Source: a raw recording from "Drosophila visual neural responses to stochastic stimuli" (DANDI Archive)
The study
The authors alter ion channel expression in single cell types of the fly's motion-detection circuit and ask how the timing of excitatory and inhibitory inputs relates to the speed tuning of the direction-selective T4 (light edges) and T5 (dark edges) cells.

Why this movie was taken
One of many recordings, from flies with manipulated inputs and from controls. By its label (T4T5_GC6f_CT1) this is a genetic control: CT1 driver, no manipulation. A living female's optic lobe is imaged by two-photon microscopy (930 nm); T4 and T5 carry GCaMP6f, brighter as calcium rises. Left: fluorescence, fixed contrast. Right: dF/F against each pixel's 25th percentile in this clip, -58.5% (black) to +356.4% (white). 195 frames, 0 to 59.69 s, each averaging 4 raw frames (first 780 of 12762), so fast changes are blurred. Times assume 13 Hz; the series header says 3 Hz, taken as an error. Visual stimuli were used, but their content and times in this clip are not stored. Stripes or uniform flicker are probably stray stimulus light. Frames appear already motion-corrected; black margins and jumps can remain (17 raw frames moved back). 1 px smoothing; no bleaching correction; scale not recorded; orientation may be rotated or mirrored.

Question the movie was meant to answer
Does T4/T5 calcium signal change during the session in an unmanipulated control fly, and if so where and when?

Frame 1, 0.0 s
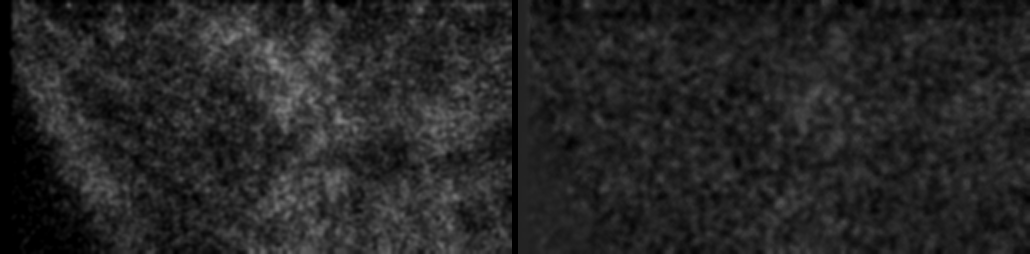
T4 and T5 neurons are the fly's first direction-selective cells, and GCaMP6f in them reports calcium as they respond to moving light edges (T4) or dark edges (T5). From other work, T4 dendrites lie in the innermost medulla layer and T5 dendrites in the first lobula layer. Both send axons to four lobula plate layers, one per preferred direction. Each dendrite combines spatially offset excitatory and inhibitory inputs with different timing, so motion in the preferred direction depolarises the cell and opens calcium channels, while opposite motion is suppressed. CT1, a wide-field GABAergic amacrine cell, supplies inhibition to both. Here the CT1 driver is present but unmanipulated, so responses should show the intact circuit's behaviour.

Now the T4/T5 population is near its resting calcium level. GCaMP6f fluorescence is dim but structured: labelled neurites form a band along the tissue edge, a second oblique band, and a broader patch beyond it. These are probably separate dendritic or axonal layers, but this view cannot assign them to neuropils. dF/F is low and grainy almost everywhere, and the faint lift over part of the oblique band is too weak to call a response. No single cells can be resolved.

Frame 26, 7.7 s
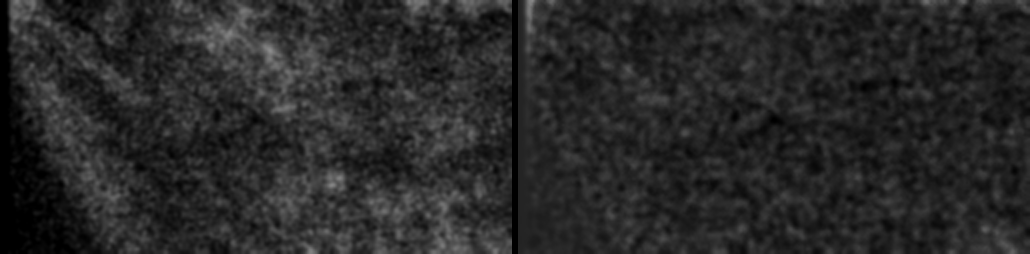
The T4/T5 population stays near its resting calcium level, with no spreading GCaMP6f rise in any of the labelled layers, apart from one small transient at the start. The faint lift over the oblique band first grows: at 0.6 s a compact patch in its lower part shines roughly three quarters above rest, and it is back at rest by 1.5 s. A rise and fall in one place without a dark partner fits calcium entering and leaving a few overlapping neurites, although part of the rise precedes the clip and a small focal shift is possible. Around 2.5 s, part of the broader patch brightens weakly beside a darkened strip, then returns to baseline. Paired gain and loss like this fits neurites shifting slightly better than calcium entering them.

By 7.7 s a thin second strand stands out just inside the edge band, with hardly any matching dF/F rise. The brain has probably moved a little, bringing different neurites into the plane; the bright dF/F rim at the tissue edge is also motion. Quiet T4/T5 cells would be expected without preferred-direction motion, but with stimulus times unknown, this silence cannot be credited to CT1 inhibition.

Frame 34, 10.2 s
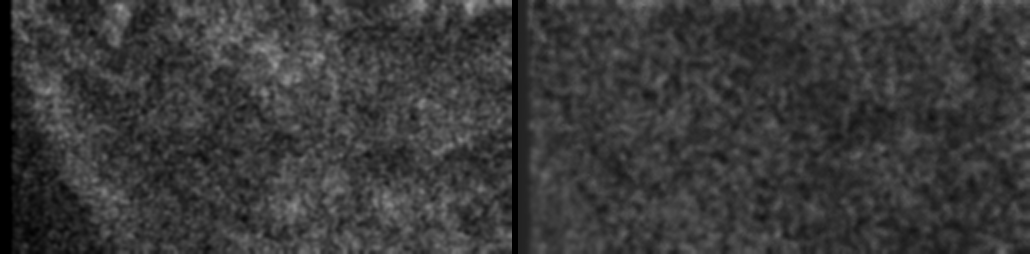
The T4/T5 population still shows no sustained, layer-wide calcium rise, but a few neurites change briefly and locally. At 8.0 s the thin strand inside the edge band gains a modest dF/F signal, gone by 8.6 s. By then a compact spot near that strand's upper end has brightened, along with a faint oblique streak across the broader patch. The streak soon fades, while the spot's dF/F weakens over the next second or so.

A second-long decline is compatible with GCaMP6f following calcium clearance in a small group of terminals or dendrites. Yet the strand dims as the spot appears, and the spot remains visible at 10.2 s with little dF/F, so different neurites entering the focal plane is at least as likely.

From about 8.3 s the whole field brightens steadily, the cell-free corner included, and typical dF/F reaches about +30% by 10.2 s. Calcium inside T4/T5 cells cannot explain that. Other control recordings brighten at the same time, so it is probably stray light from a screen that is growing brighter over seconds, as a light edge sweeping into view would make it. Such an edge is what T4 cells respond to, but no clear neural response has followed yet.

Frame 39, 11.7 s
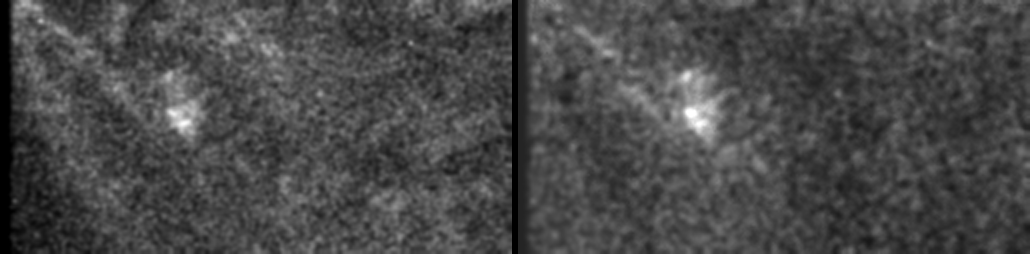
A compact group of T4/T5 neurites now produces the clip's first strong local GCaMP6f signal, while the screen is probably still brightening. At 11.1 s the site is indistinguishable from its surroundings; by 11.4 s a small branched cluster appears just inside the thin strand, and by 11.7 s its brightest puncta approach the top of the dF/F scale. The strand brightens too, while the broader patch rises only with the field-wide stray light.

This is probably calcium entering a few neighbouring terminals or dendrites, since GCaMP6f can rise this fast and a moving edge would drive only the cells viewing the part of visual space it is crossing. Tissue movement could have brought brighter neurites into focus, as the cluster changes shape and the strand reappears with it. However, the anatomy shifts little within the plane, and a second recording of this genotype with a closely matching field lights the same site within about 0.3 s of the same time. A response to the shared stimulus explains that better than chance movement. Rising light favours T4 as the cell type, but the label does not separate T4 from T5.

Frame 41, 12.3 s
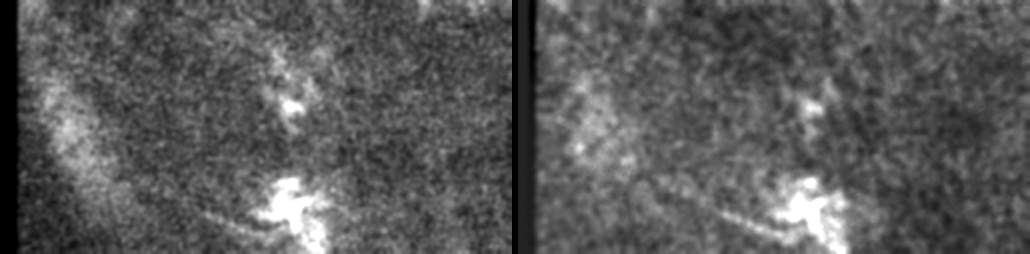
Activity now passes from the first cluster to T4/T5 neurites farther along the same arc, as expected when a moving edge leaves one set of receptive fields and enters the next. By 12.0 s the 11.7 s cluster has all but vanished, while a faint, arc-shaped patch appears farther along the tissue and the upper end of the edge band brightens.

By 12.3 s a branched arbor with a thin process exceeds the top of the dF/F scale near the arc's position. A smaller cluster lights up above it, and the bright stretch of the edge band has moved toward its middle. The arbor could be one strongly labelled cell's dendrite or terminal, or several overlapping ones.

The first cluster fades within about 0.3 s, which is fast for GCaMP6f, so a small focal change may contribute. But the anatomy stays within a few pixels of its usual place, and another control with a closely matching field shows the same step to the same place at nearly the same time. The uniform stray light is also still climbing, so part of the dF/F everywhere is not neural.

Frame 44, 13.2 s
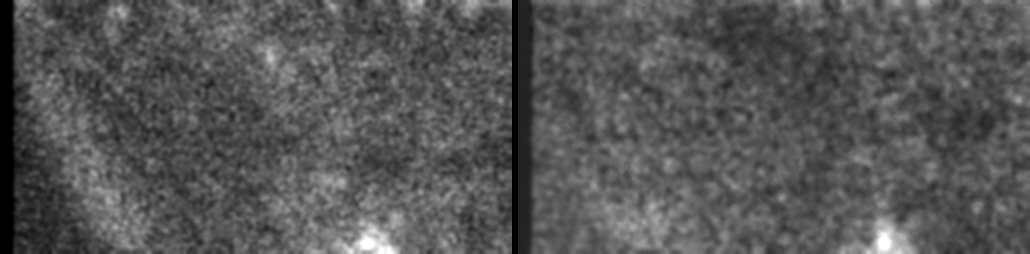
T4/T5 activity completes a sweep along two layers at once, in an order that fits neighbouring cells being driven in turn. The arbor's brightest part shifts along its layer by 12.6 s, leaves a compact remnant at the field's border by 12.9 s and dims by 13.2 s. The edge band's raised signal moves the same way: with stray light removed, its brightest stretch passes from mid-band at 12.3 s to the lower end at 12.9 s, then almost returns to rest. At 12.6 s a thin process joins the two sites; it may be an axon carrying depolarisation between a dendritic layer and a terminal layer.

From other work, columns keep their retinotopic order in the T4 and T5 input layers [PMC6338461], so a moving edge would light corresponding positions in turn. The field-wide brightening, which began about 5 s ago, is nearly complete, so a light edge that has almost crossed the screen is a reasonable guess for the cause. Another control with a closely matching field repeats this sequence within about 0.3 s. Movement can still blur individual steps, and the stimulus itself is not recorded here.

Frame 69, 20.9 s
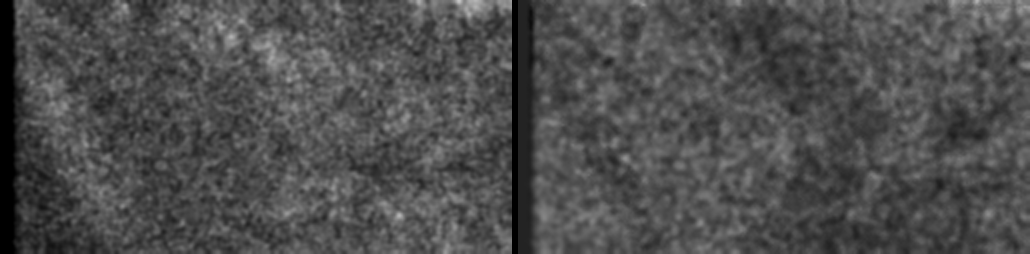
The T4/T5 population has returned to its resting calcium level and stays there, so the 11.4 to 13.2 s activity stands out as a discrete episode. The last bright remnant at the field's border is gone by 14.5 s, along with the edge band's residual signal. GCaMP6f could fade this fast as calcium is pumped out once a moving edge has left these cells' receptive fields.

dF/F does not return to zero, however: it levels off at about +80% over the whole field, including the cell-free corner, from roughly 13.5 to 20 s. This is light added evenly to the image, probably from a screen that now stays bright, and not calcium. Because the added light is the same everywhere, the brighter labelled layers show the smaller percentage rise, so the dF/F deficits along the edge and oblique bands are not falls in calcium. Steady brightness without motion is not expected to drive T4 or T5, which fits their silence.

The edge band, oblique band and broader patch remain recognisable, much as before the episode. Isolated specks do not persist, and no new wave of activity appears. By 20.9 s the background has just begun to fall.

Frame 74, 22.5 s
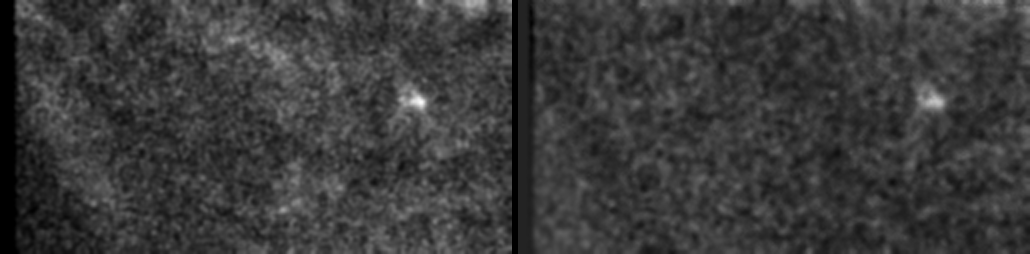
A small group of T4/T5 neurites, perhaps the terminal or dendrite of one cell, now shows a clear local calcium transient that stays in place. Nothing marks the site at 21.2 s. By 21.5 s a small branched GCaMP6f signal appears beyond the oblique band, and by 21.8 s its core reaches the top of the dF/F scale, about 2.8 times rest once stray light is removed. It then dims in place, staying clearly raised at 22.2 and 22.5 s. A fast rise and slower fall fit calcium entering through voltage-gated channels and then being cleared as the indicator unbinds.

The edge and oblique bands stay in place throughout. The background is falling, from about +70% to +30% dF/F, so stray light cannot produce this rise. Its outline varies a little, so a small focal shift is not excluded.

A dimming screen could mean a dark edge, the stimulus for T5. Yet two other control recordings with the same falling background show no such signal at this time, one of them in a closely matching field. Spontaneous depolarisation, or drive that this cell alone received, is therefore at least as likely as a response shared with other flies.

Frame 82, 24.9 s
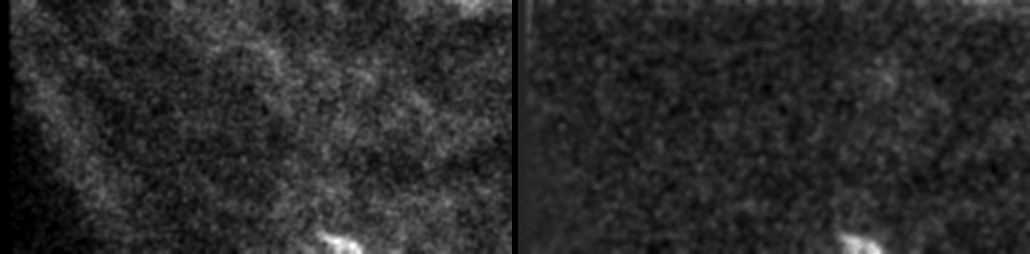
The first local transient ends, and a different small group of T4/T5 neurites becomes active as the screen probably finishes darkening. The earlier cluster still glows in place at 22.8 s, is nearly gone at 23.1 s and has vanished by 23.4 s, leaving the edge and oblique bands recognisable. That still fits calcium clearance, though holding nearly steady and then dropping so fast is less smooth than a simple GCaMP6f decay, so loss of focus may contribute.

By 24.6 s a branched signal appears at the field's lower border, close to where the 13.2 s remnant lay, and by 24.9 s it is compact and near the top of the dF/F scale. This is probably calcium entering one or a few cells' dendrites or terminals. The border cuts the cluster off, so its full size is unknown. Two other control recordings also become active between about 24.3 and 25.8 s, one of them near this same site, so a shared stimulus event, perhaps a passing dark edge acting on T5, explains it better than tissue sliding into view.

Fainter patches between the edge and oblique bands at 23.4 and 24.0 s are too brief to call responses. The background has by now fallen almost to its starting level.

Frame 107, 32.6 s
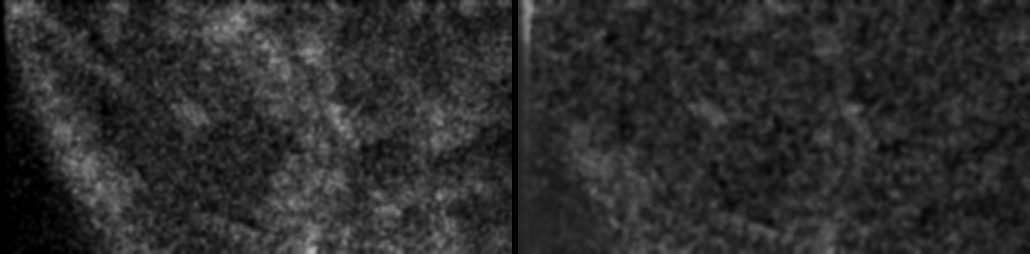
The T4/T5 population stays mostly near resting calcium, with a few weak, local GCaMP6f rises in different neurites and no layer-wide response. The strong border cluster fades to a trace by 25.5 s and is gone by 26.2 s. From 27.4 s a fan-shaped group in the far part of the broader patch brightens moderately, to about half above rest, and stays raised until 28.6 s. A short neurite segment nearer the oblique band joins it from 28.0 s and is strongest at 28.6 to 28.9 s. The fan is back at baseline by 29.2 s, while the segment weakens unevenly.

Lasting more than a second in one place makes the fan a plausible small transient in several overlapping arbors. A control with a closely matching field shows a similar fan at 28.6 to 29.2 s, so a shared stimulus may drive it even though the screen seems dark and steady. The brain or its alignment shifts at about 29 s, which blurs how both signals end.

The streaks at the far border at 31.4 s are less convincing, because that frame is shifted. From 32.0 to 32.6 s the lower edge band, a spot between the bands and short streaks near the oblique band are slightly raised together. This could be weak activity at several sites or a focal shift.

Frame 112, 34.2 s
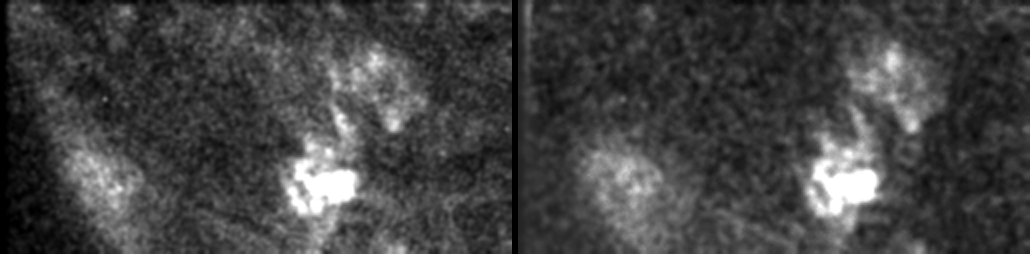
T4/T5 neurites now show the clip's second multi-site GCaMP6f episode, probably calcium entering connected or retinotopically matched parts of the circuit as a second light stimulus begins. The weak rises at 32.6 s do not persist. From 32.9 to 33.5 s a few spots at the upper end of the oblique band brighten slightly. By 33.8 s they have faded, while faint signals appear lower along that band, in the broader patch and in the edge band.

By 34.2 s all three of these sites are strong: a lobed cluster exceeds the dF/F scale, a curved patch lies beyond it, and a limited stretch of the lower edge band glows. Short processes reach from the cluster toward the curved patch and could be axons or dendritic branches.

Stray light in the cell-free corner has just started to climb again, as it did before the 12.3 s episode. This time the lower sites light first, within a second of the start. Another control with a closely matching field shows nearly the same pattern one frame later. A shared stimulus is therefore the best explanation, though a small focal shift could still contribute because the upper edge band dims.

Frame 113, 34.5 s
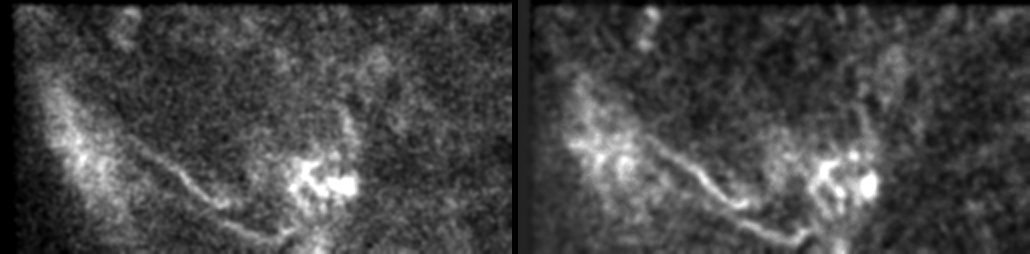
T4/T5 activity now moves on along the layers rather than simply decaying, and labelled processes link two of the active sites. The lobed cluster dims in place, and its saturated mass resolves into a branched skeleton with bright puncta, as expected if calcium is falling first in the finer neurites while thicker branches or terminals stay loaded. The curved patch beyond it falls almost to baseline, while the edge band's raised GCaMP6f signal extends toward its upper end.

Two thin, wavy segments now run from the edge band to the cluster's base. They are probably one or two axons, and their joint brightening with both ends suggests that these sites belong to the same cells. A similar process appeared at 12.6 s, one step after the earlier arbor.

The direction, however, is reversed. At 12.3 to 12.6 s the edge band's signal moved toward its lower end; now it moves toward the upper end. A light edge crossing the screen the opposite way would do this in a retinotopic layer. These segments appear abruptly as the curved patch vanishes, so a small focal change may also contribute.

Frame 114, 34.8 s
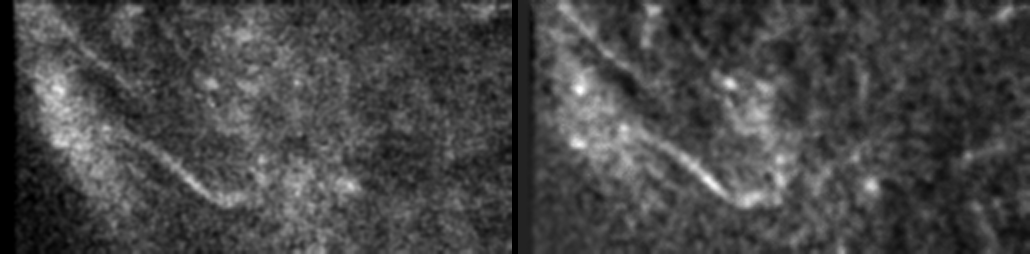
The active zone moves from one set of T4/T5 neurites to their neighbours, in step across two layers. The lobed cluster collapses to a dim remnant with one compact spot, while the adjacent, higher stretch of the oblique band brightens moderately. In the edge band, GCaMP6f signal also shifts toward the upper end, where puncta appear.

The processes follow this order: the segment running to the cluster's base disappears, the next one persists almost in place, and a new parallel one appears farther up. Parallel, probably axonal processes lighting in sequence would fit retinotopically ordered cells being driven one after another by a moving edge.

The persistent process argues against a large sideways movement, and a control with a closely matching field passes through much the same sequence at the same time. The cluster's near-complete loss in 0.3 s is fast for GCaMP6f clearance if the 13 Hz timing is right, and a dark dF/F strip lies between the upper processes. A small focal change may therefore sharpen the step, but it is unlikely to explain all of it.

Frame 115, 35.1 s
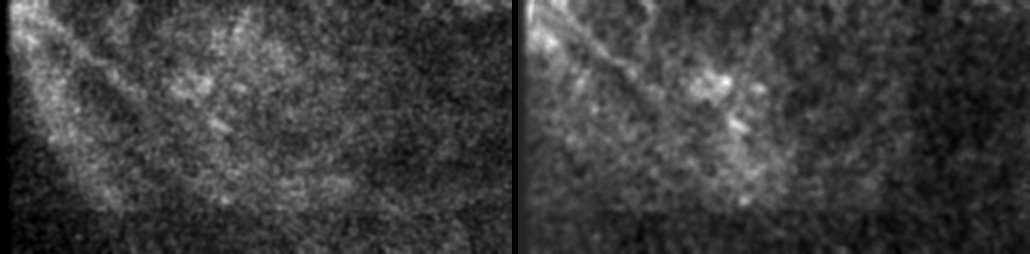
T4/T5 activity continues along both layers in the same direction, reaching the upper end of the edge band, while the oblique band stays active nearby. GCaMP6f in the edge band's middle stretch falls and its uppermost end now glows, so the signal has crossed most of the band in about a second. In the oblique band, the raised signal gathers into several puncta in its higher part, with a weaker tail below, and the old cluster's compact spot is gone.

The process that persisted at 34.8 s vanishes, leaving mainly the one farther up, roughly in place. Neighbouring cells being driven in turn by a moving edge would produce this matched order across two layers, as at 12.3 to 13.2 s but in the opposite direction.

However, a dim strip along the lower border shows that motion correction shifted part of this average, so the brain probably moved now. Averaging displaced frames could blur a thin process, and the accompanying focal change could carry neurites in or out of view. The order supports a travelling response, but this step's speed and extent are unreliable.

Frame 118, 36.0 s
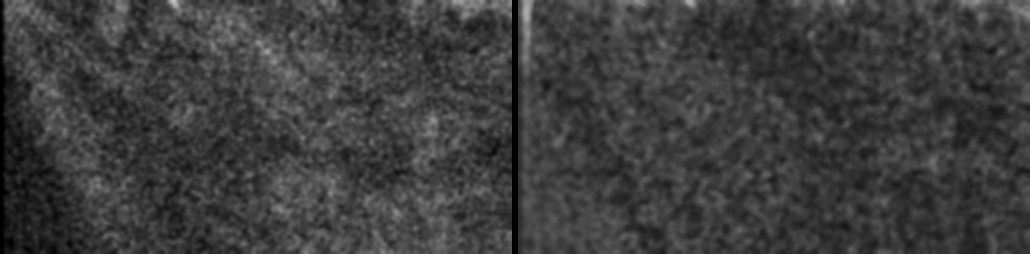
The second episode ends here, and the T4/T5 population returns to near-resting calcium. By 35.4 s the oblique band's bright puncta are gone from their earlier positions. A smaller, dimmer group lies farther up the band, trailed by a diffuse GCaMP6f lift along the stretch just active. The thin process and edge band dim too. Only the diffuse lift remains at 35.7 s, and at 36.0 s dF/F is uniform, raised about a third by stray light alone.

The last upward step fits a moving edge leaving these cells' receptive fields. The tissue has also moved: since the shifted 35.1 s frame, landmarks in the broader patch sit slightly lower. That is opposite to the direction of the activity, so displacement does not create the upward travel, although it may have taken some puncta out of focus. The diffuse lift is good evidence for calcium. It fades over several frames, as clearance and indicator unbinding in overlapping fine neurites would produce, while the bands stay recognisable. A small bright spot at the upper border is probably tissue entering view as the field slides down, though a last active neurite is possible.

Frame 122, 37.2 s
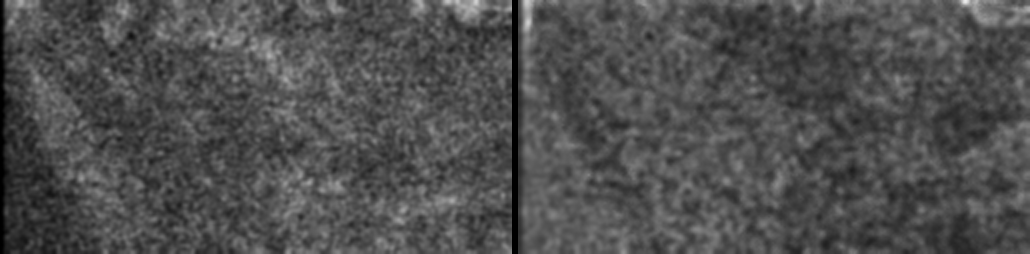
The T4/T5 population stays near resting calcium after the second episode, with no new wave along either layer. The diffuse lift in the oblique band does not return, although the band is still recognisable in GCaMP6f fluorescence. This fits cells that have cleared their calcium and are not being strongly driven.

Meanwhile the background climbs strongly, from about +35% dF/F at 36.0 s to nearly +70% at 37.2 s, in the cell-free corner as much as in the tissue. The screen is probably still brightening, as a light edge fills the part of it that these cells do not view. The labelled bands show the smaller percentage rise because they were brighter to begin with, so their apparent deficits are not falls in calcium.

The small spot at the upper border fades within a frame. In the far upper corner, a labelled patch reaches further into the field at 36.3 s, recedes somewhat, then extends again by 37.2 s, with dF/F brightest along its rim. Tissue sliding down since 35.1 s would produce such a rim, so movement is likelier than a transient. A slight lift in the far lower part of the broader patch, beside a darker zone, fits the same displacement.

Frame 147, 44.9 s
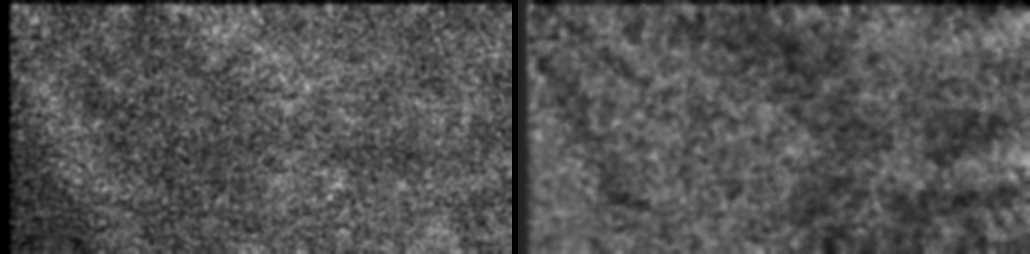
The T4/T5 population stays near resting calcium for almost eight seconds, with no multi-site episode or travelling activity like those around 12 and 34 s. Over the same time stray light sits on a second plateau, at about +85 to +90% dF/F from roughly 39 to 42 s, then begins to decline unevenly. A bright, steady screen without motion is a poor stimulus for T4 and T5, so silence is expected. The edge band, oblique band and broader patch remain recognisable in GCaMP6f fluorescence, so the layers have not left the view.

The dF/F deficits along the oblique and edge bands do not mean falling calcium: evenly added light raises the brighter layers by a smaller percentage. A spot in the broader patch stands out at 39.7 s with no clear dF/F rise, so it is not a convincing transient.

The brain probably also shifts. The bright upper-corner patch recedes, streaks cross the broader patch at 43.1 s as the margins jump, and the margins widen again by 44.9 s. The lift in the far part of the broader patch keeps its darker neighbour throughout, which favours displacement. By 44.9 s streaks at the far border are brighter, but their dark flanks suggest movement too; weak local calcium entry cannot be excluded.

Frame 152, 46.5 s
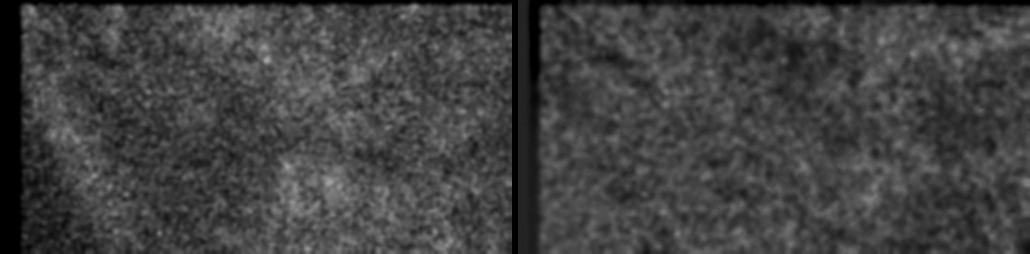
The T4/T5 population remains mostly near resting calcium while the screen probably darkens, and one weak local signal appears at the end. Field-wide dF/F falls from about +78% at 44.9 s to +50% at 46.5 s, in the cell-free corner as well. Calcium cannot fall where there are no labelled cells, so stray light is fading, as a dark edge crossing the screen would make it do.

The streaks at the far border weaken unevenly from 45.2 s, return in part at 46.2 s and are almost gone by 46.5 s. As the motion-correction margin widens over the same period, neurites shifting near the border explain them better than a calcium transient.

By 46.5 s a compact part of the broader patch, where the 34.2 s cluster lay, stands out. dF/F hides most of this because the background is dropping at the same time; with the background removed, the patch gains about a third over the frame before. The shifted margin means a focal change is possible. However, a control with a closely matching field brightens at the corresponding place at 46.8 s, so a weak response of a few cells, perhaps T5, is plausible.

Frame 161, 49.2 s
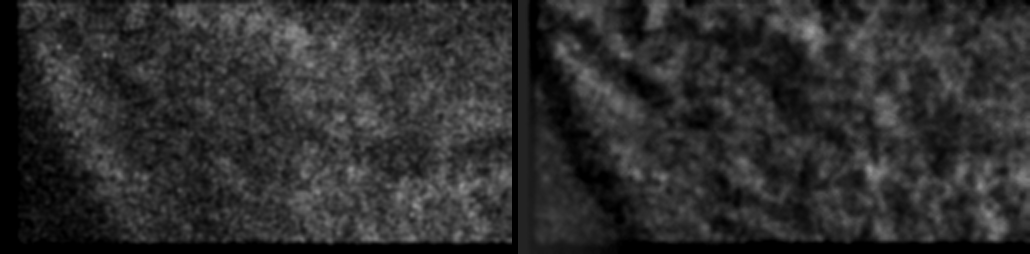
A small group of T4/T5 neurites now brightens along the inner side of the oblique band before the field shifts. At 47.1 s a diffuse oblique streak rises in dF/F with no dark partner, and a weaker trace remains at 47.4 s, when short neurite segments in the upper oblique band also stand out. This is probably brief calcium entry: it covers the stretch that held the diffuse lift at 35.7 s, and a control with a closely matching field shows the same streak at 47.4 s. The background is falling at the time, so a dark edge acting on T5 is a reasonable guess.

Between 48.3 and 48.6 s the motion-correction margins switch sides, and dF/F abruptly shows a raised strip along the edge band with a deficit on its outer side. A similar pair appears at the upper oblique band. The anatomy is displaced inward and upward as a whole, which would produce such pairs, whereas calcium entry should not darken the neighbouring tissue. The pattern persists at 49.2 s. Either the brain moved or the alignment of these frames changed.

Stray light continues the decline that began before 45 s, leaving labelled structures in sharper contrast. No further neural response accompanies the displacement.

